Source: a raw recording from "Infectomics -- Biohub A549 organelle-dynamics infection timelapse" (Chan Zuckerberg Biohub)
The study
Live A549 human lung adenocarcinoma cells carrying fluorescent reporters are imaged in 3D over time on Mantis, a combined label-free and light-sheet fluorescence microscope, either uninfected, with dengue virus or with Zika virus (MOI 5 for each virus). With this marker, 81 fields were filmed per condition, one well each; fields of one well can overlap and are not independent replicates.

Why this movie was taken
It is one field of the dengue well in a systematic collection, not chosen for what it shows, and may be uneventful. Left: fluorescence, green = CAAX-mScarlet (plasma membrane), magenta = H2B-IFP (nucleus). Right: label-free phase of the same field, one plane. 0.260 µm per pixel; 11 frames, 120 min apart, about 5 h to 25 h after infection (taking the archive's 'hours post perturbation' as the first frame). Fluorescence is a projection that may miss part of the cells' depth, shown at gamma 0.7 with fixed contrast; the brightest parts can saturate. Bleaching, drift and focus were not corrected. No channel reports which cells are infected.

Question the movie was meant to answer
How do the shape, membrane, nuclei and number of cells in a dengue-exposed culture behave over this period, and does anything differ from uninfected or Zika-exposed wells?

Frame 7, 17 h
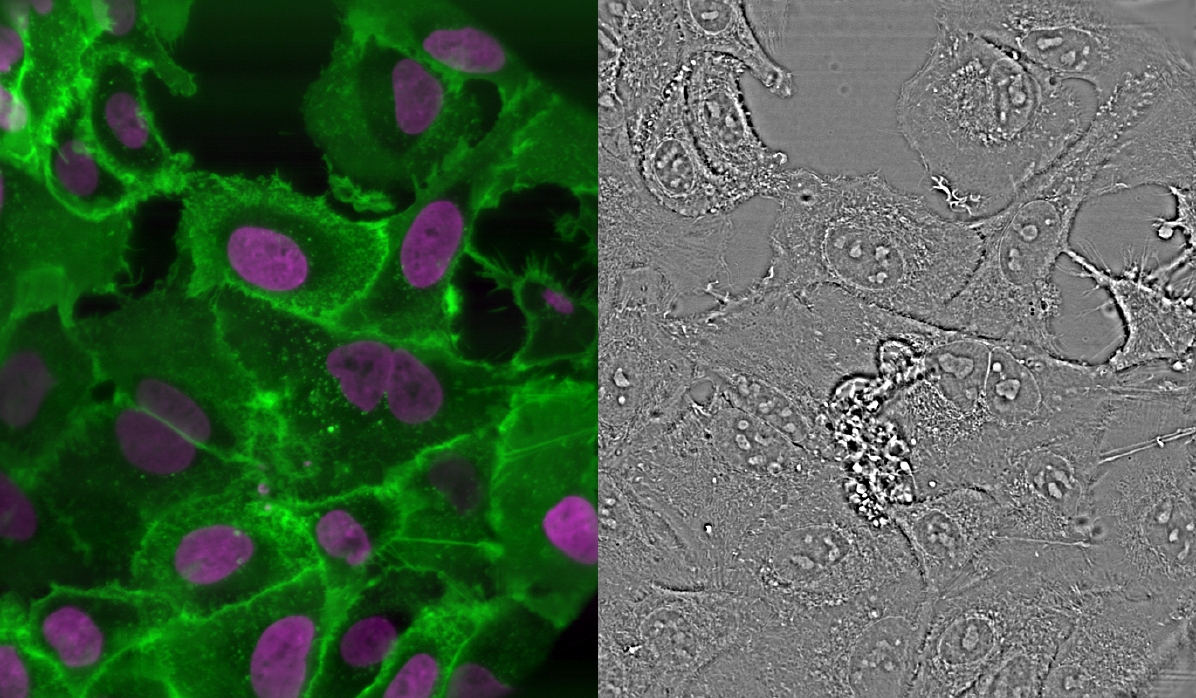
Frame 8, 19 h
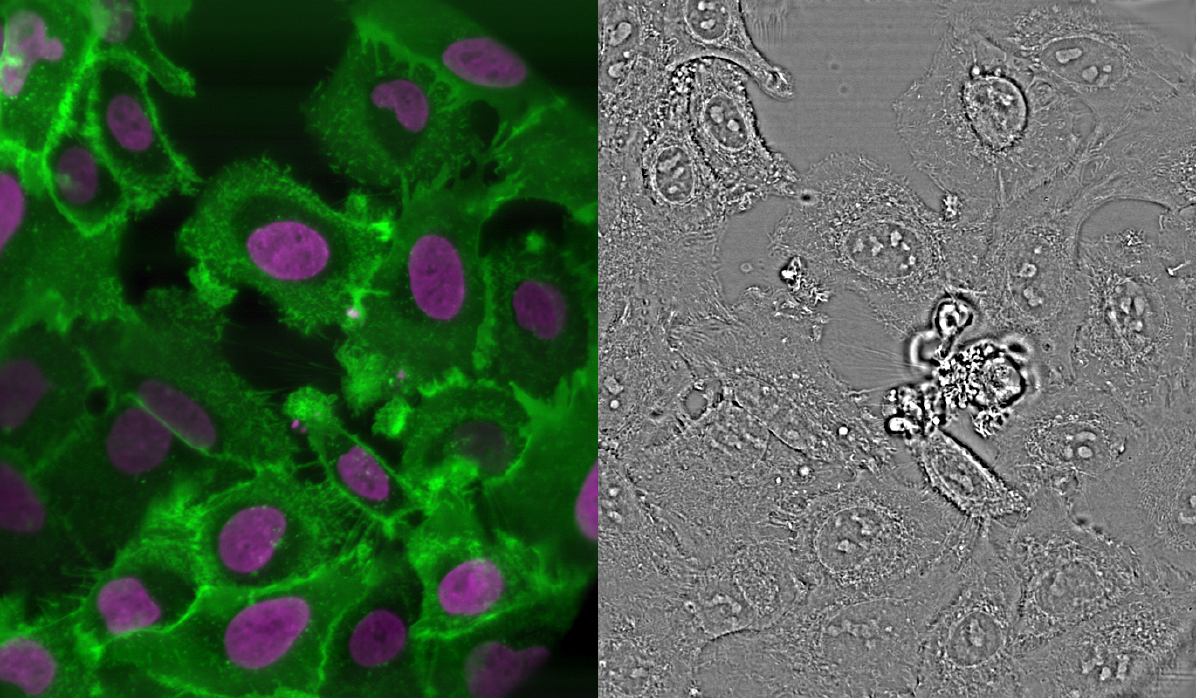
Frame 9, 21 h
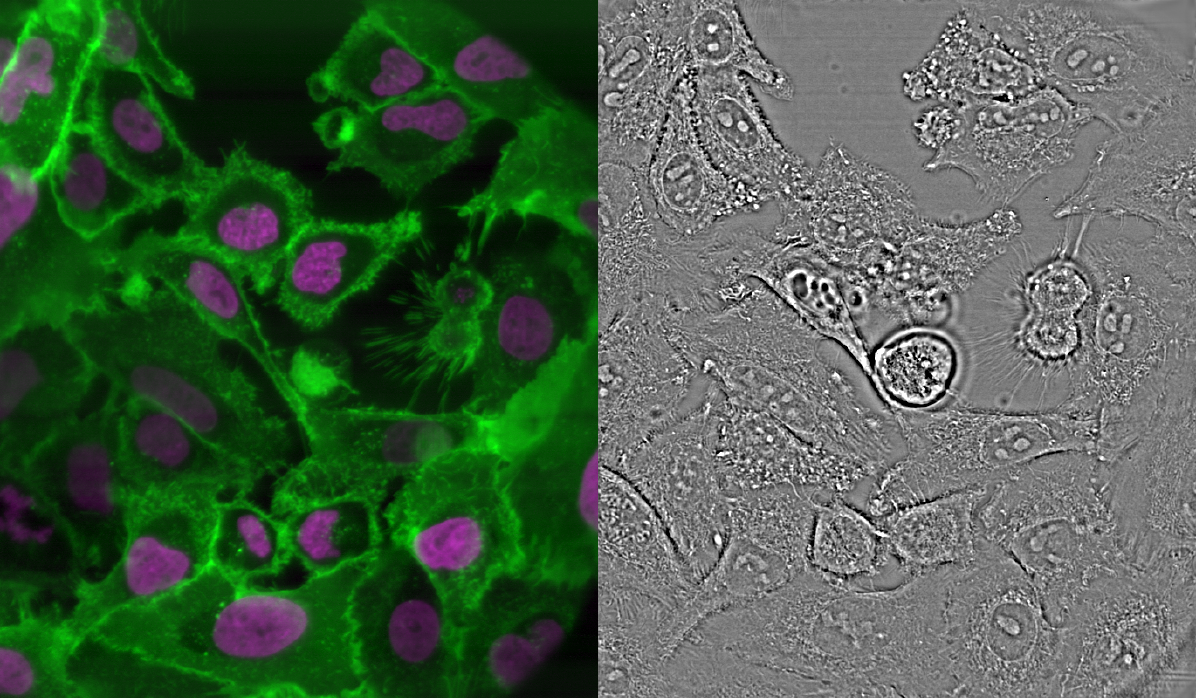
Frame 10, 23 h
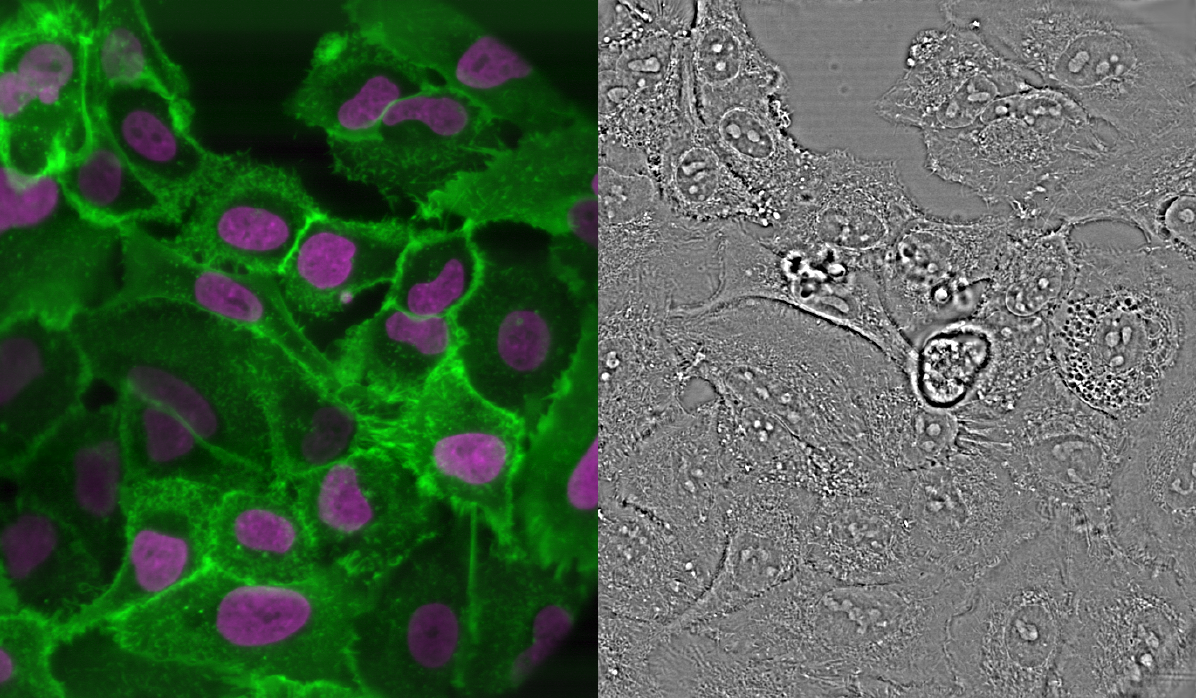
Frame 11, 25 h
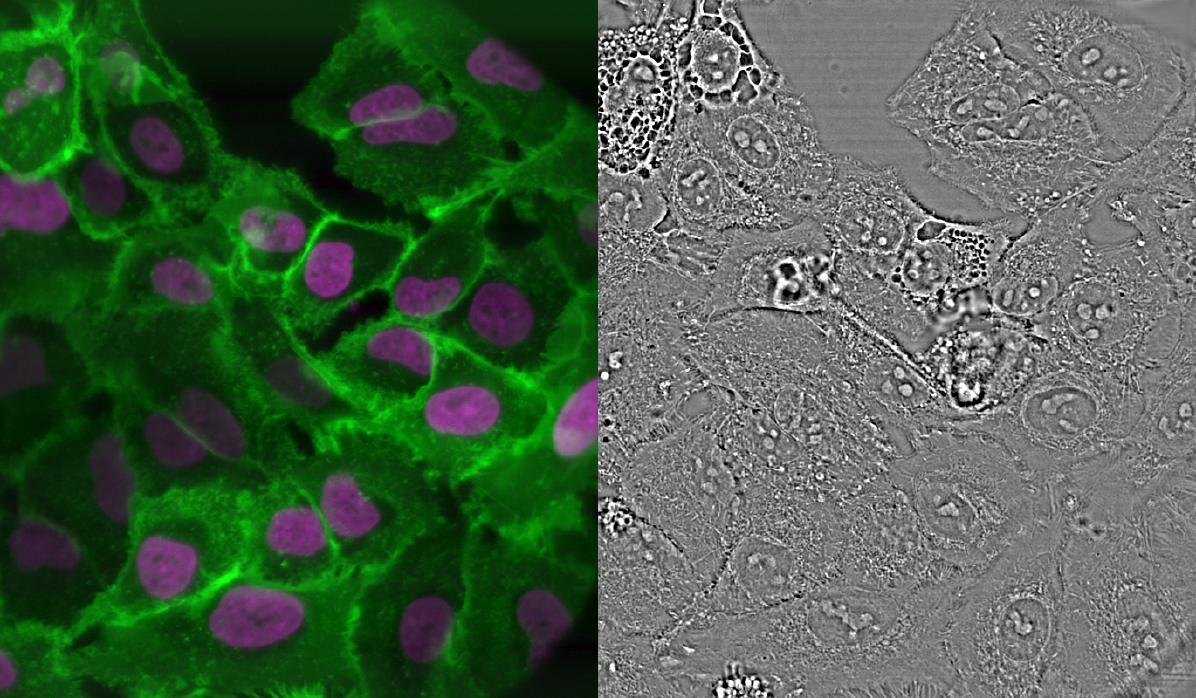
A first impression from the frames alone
Vacuolation is transient and asynchronous between cells. One spread cell is packed with vacuoles around an intact nucleus at 23 h and has almost none at 25 h, while distant cells that were not obviously vacuolated become foamy. Clearance within two hours argues against an irreversible death programme. The spread over separated cells argues against a single local source, but not against a well-wide trigger. Flavivirus-linked vacuoles described elsewhere are ER-derived; rapid resolution and the lack of clear CAAX rims leave swollen endolysosomes, dilated ER and macropinosomes all open. A two-hour interval would miss many pulses, so single time points could underestimate how many cells vacuolate.

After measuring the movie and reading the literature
Two bubble-filled cells cleared within two hours
In a dengue-exposed culture, two of the three lung cells that held fluid-like bubbles at 23 hours had lost them by 25 hours while still spread and with an intact nucleus, and other cells became bubbly only then; whether the virus caused this was not tested.

What could not be tested comes first: no density-matched uninfected field, no z-stack, no infection or organelle marker, nothing after 25 h. Virus causation, the swollen compartment and long-term fate are inference.

Seen. At 23 h one spread cell beside two new daughters is packed with dark, micrometre-sized holes around an intact nucleus; at 25 h it is nearly clear. Dark area round its nucleus goes 7.1, 16.1, 6.2% at 21, 23, 25 h, with H2B at 65-68 and sharp nuclear detail. Three other cells are foamy at 25 h but not at 23 h. In dengue field B_3_004000 another cell is normal at 21 h, foamy at 23 h and foam-free at 25 h, when a different cell has become foamy. In B_3_001004 a small cluster shrinks but persists. So 2 of 3 dengue-field cells vacuolated at 23 h had cleared by 25 h.

Against. In the second clearing cell the perinuclear dark fraction stayed at 14.1% at 25 h (18.6% at 23 h); a blebbed corpse overlies that ring, which also weakens identity. Zika cells vacuolated at 21-23 h did not clear cleanly, so I do not extend recovery to Zika.

Controls. No foamy cell was seen in two uninfected fields: 0 of 59 nuclei at 25 h against 5 of 37 in dengue. That is one well each, counted unblinded, and the uninfected fields are denser. A virus link is likely, not shown.

Could the data processing make this? The phase panel is a single plane, not a projection or average, so projection cannot create the holes; vacuoles moving out of plane could mimic clearance. Sharp nuclei make this unlikely, not impossible. The fluorescence is a projection at gamma 0.7, so missing CAAX rims say little. Two-hour sampling hides onset and duration.

The first reader's reading is partly supported. Heavy vacuolation did not lead to immediate death in these two cells. Asynchrony is shown in two dengue fields. That many pulses are missed is plausible, but two recoveries give no rate.

The record has no paper. The nearest opened work is BK polyomavirus, with reversible vacuolation in a fraction of kidney cells, some dying first; for flaviviruses, Zika vacuoles described as a paraptosis signature. What is left as new is loss within two hours in two followed cells of a dengue-exposed culture, which I did not find in open papers. Decisive tests: density-matched controls scored blind, z-stacks, frequent imaging past 25 h, ER-lumen and LAMP1 markers, and viral antigen afterwards.

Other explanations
1. Sparse culture, cumulative light or well-specific stress without a viral cause (about 30%). For: nuclei at 25 h are 21, 8, 8 (dengue) and 12 (Zika) against 27 and 32 uninfected; lateness also fits accumulating light. Against: the first clearing cell lay within the sheet, and dengue fields were no denser at 5 h (16, 8, 8), when no foamy cell was seen in the two viewed. Not settled without density-matched controls.
2. Vacuoles leaving the single phase plane (about 8%). Against: nuclear detail stays sharp in the same plane and the first cell is flat. Not excluded without z-stacks.
3. Wrong identity at 25 h: about 5% for the first cell, about 15% for the second, where the corpse overlaps the nucleus; a neighbour with a dim nucleus and CAAX puncta is the likelier corpse, by inference.
4. Irreversible paraptosis-like death: immediate death is contradicted in the two cleared cells only; later death, and death of the other cells, is open.
5. Medium or temperature pulse: asynchrony between neighbours argues against it, does not exclude it.
6. Debris uptake from corpses: possible for the gap-edge cell, which lies beside debris; not apparent at the far-corner cells.

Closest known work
PMC11581322 (passages opened), nearest: BK polyomavirus causes reversible vacuolation in only a fraction of kidney cells; late-wave vacuolation also seems transient although some vacuolized cells die first; vacuoles are acidic endolysosomes. Same: virus-linked, transient, patchy. Differs: DNA virus, primary kidney cells, high-dose early wave lasting many hours, late wave around lysed cells.
PMC9555206 (passages opened), nearest for flaviviruses: Zika vacuoles in neural progenitors as a paraptosis signature, citing massive vacuolization in HeLa, fibroblasts and astrocytes. Differs: Zika, treated as a death route, no single-cell clearance in the passages read. The primary Zika paper was not reached under the id tried.
PMC11496782 (passages opened): label-free JEV-infected Vero cells with relatively static perinuclear structures; no transient foam in passages read.
PMC8121593 (abstract only): dengue exposure vacuolates monocytic blood cells; clearance not mentioned there.
PMC10803372 (abstract only): drug-induced, rapid, reversible endolysosomal vacuolation; no virus.
Left as new: loss of heavy vacuolation within 2 h in two followed cells of a dengue-exposed A549 culture.

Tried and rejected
Clustered-hole detector: finds foamy dengue cells but largely misses large Zika lacunae (9, 1, 0 at 21-25 h though plainly visible), so its zeros count only for small-hole foam. Eye counts were not blind. Frames 1-6 of B_3_001004 were not viewed, only run through the detector (at most 2 holes). B_3_004000 gave 5, 1, 4 clustered holes at 5, 7, 9 h; not followed up, so minor early vacuoles cannot be excluded.
Perinuclear dark fraction in B_3_004000 at 25 h went against clearance (14.1%); set aside because a corpse overlies the ring.
CAAX rim test: rim minus lumen 0.4 to 4.8 grey levels in foamy windows, -5.3 to 3.3 elsewhere. One foamy window is clearly above zero (3.5, s.e.m. 0.7) but its 21 h window was similar (3.1), so no added rim was shown; insensitive in a projection.
Cell-free-box check: SD rose 5.2 to 12.6 over 19-25 h; I suspect cells entering the box, so focus was not independently settled; whole-image sharpness rose 23.5 to 26.7.
One nuclear match at 17 h was wrong and discarded. The third uninfected movie could not be opened (limit of five).

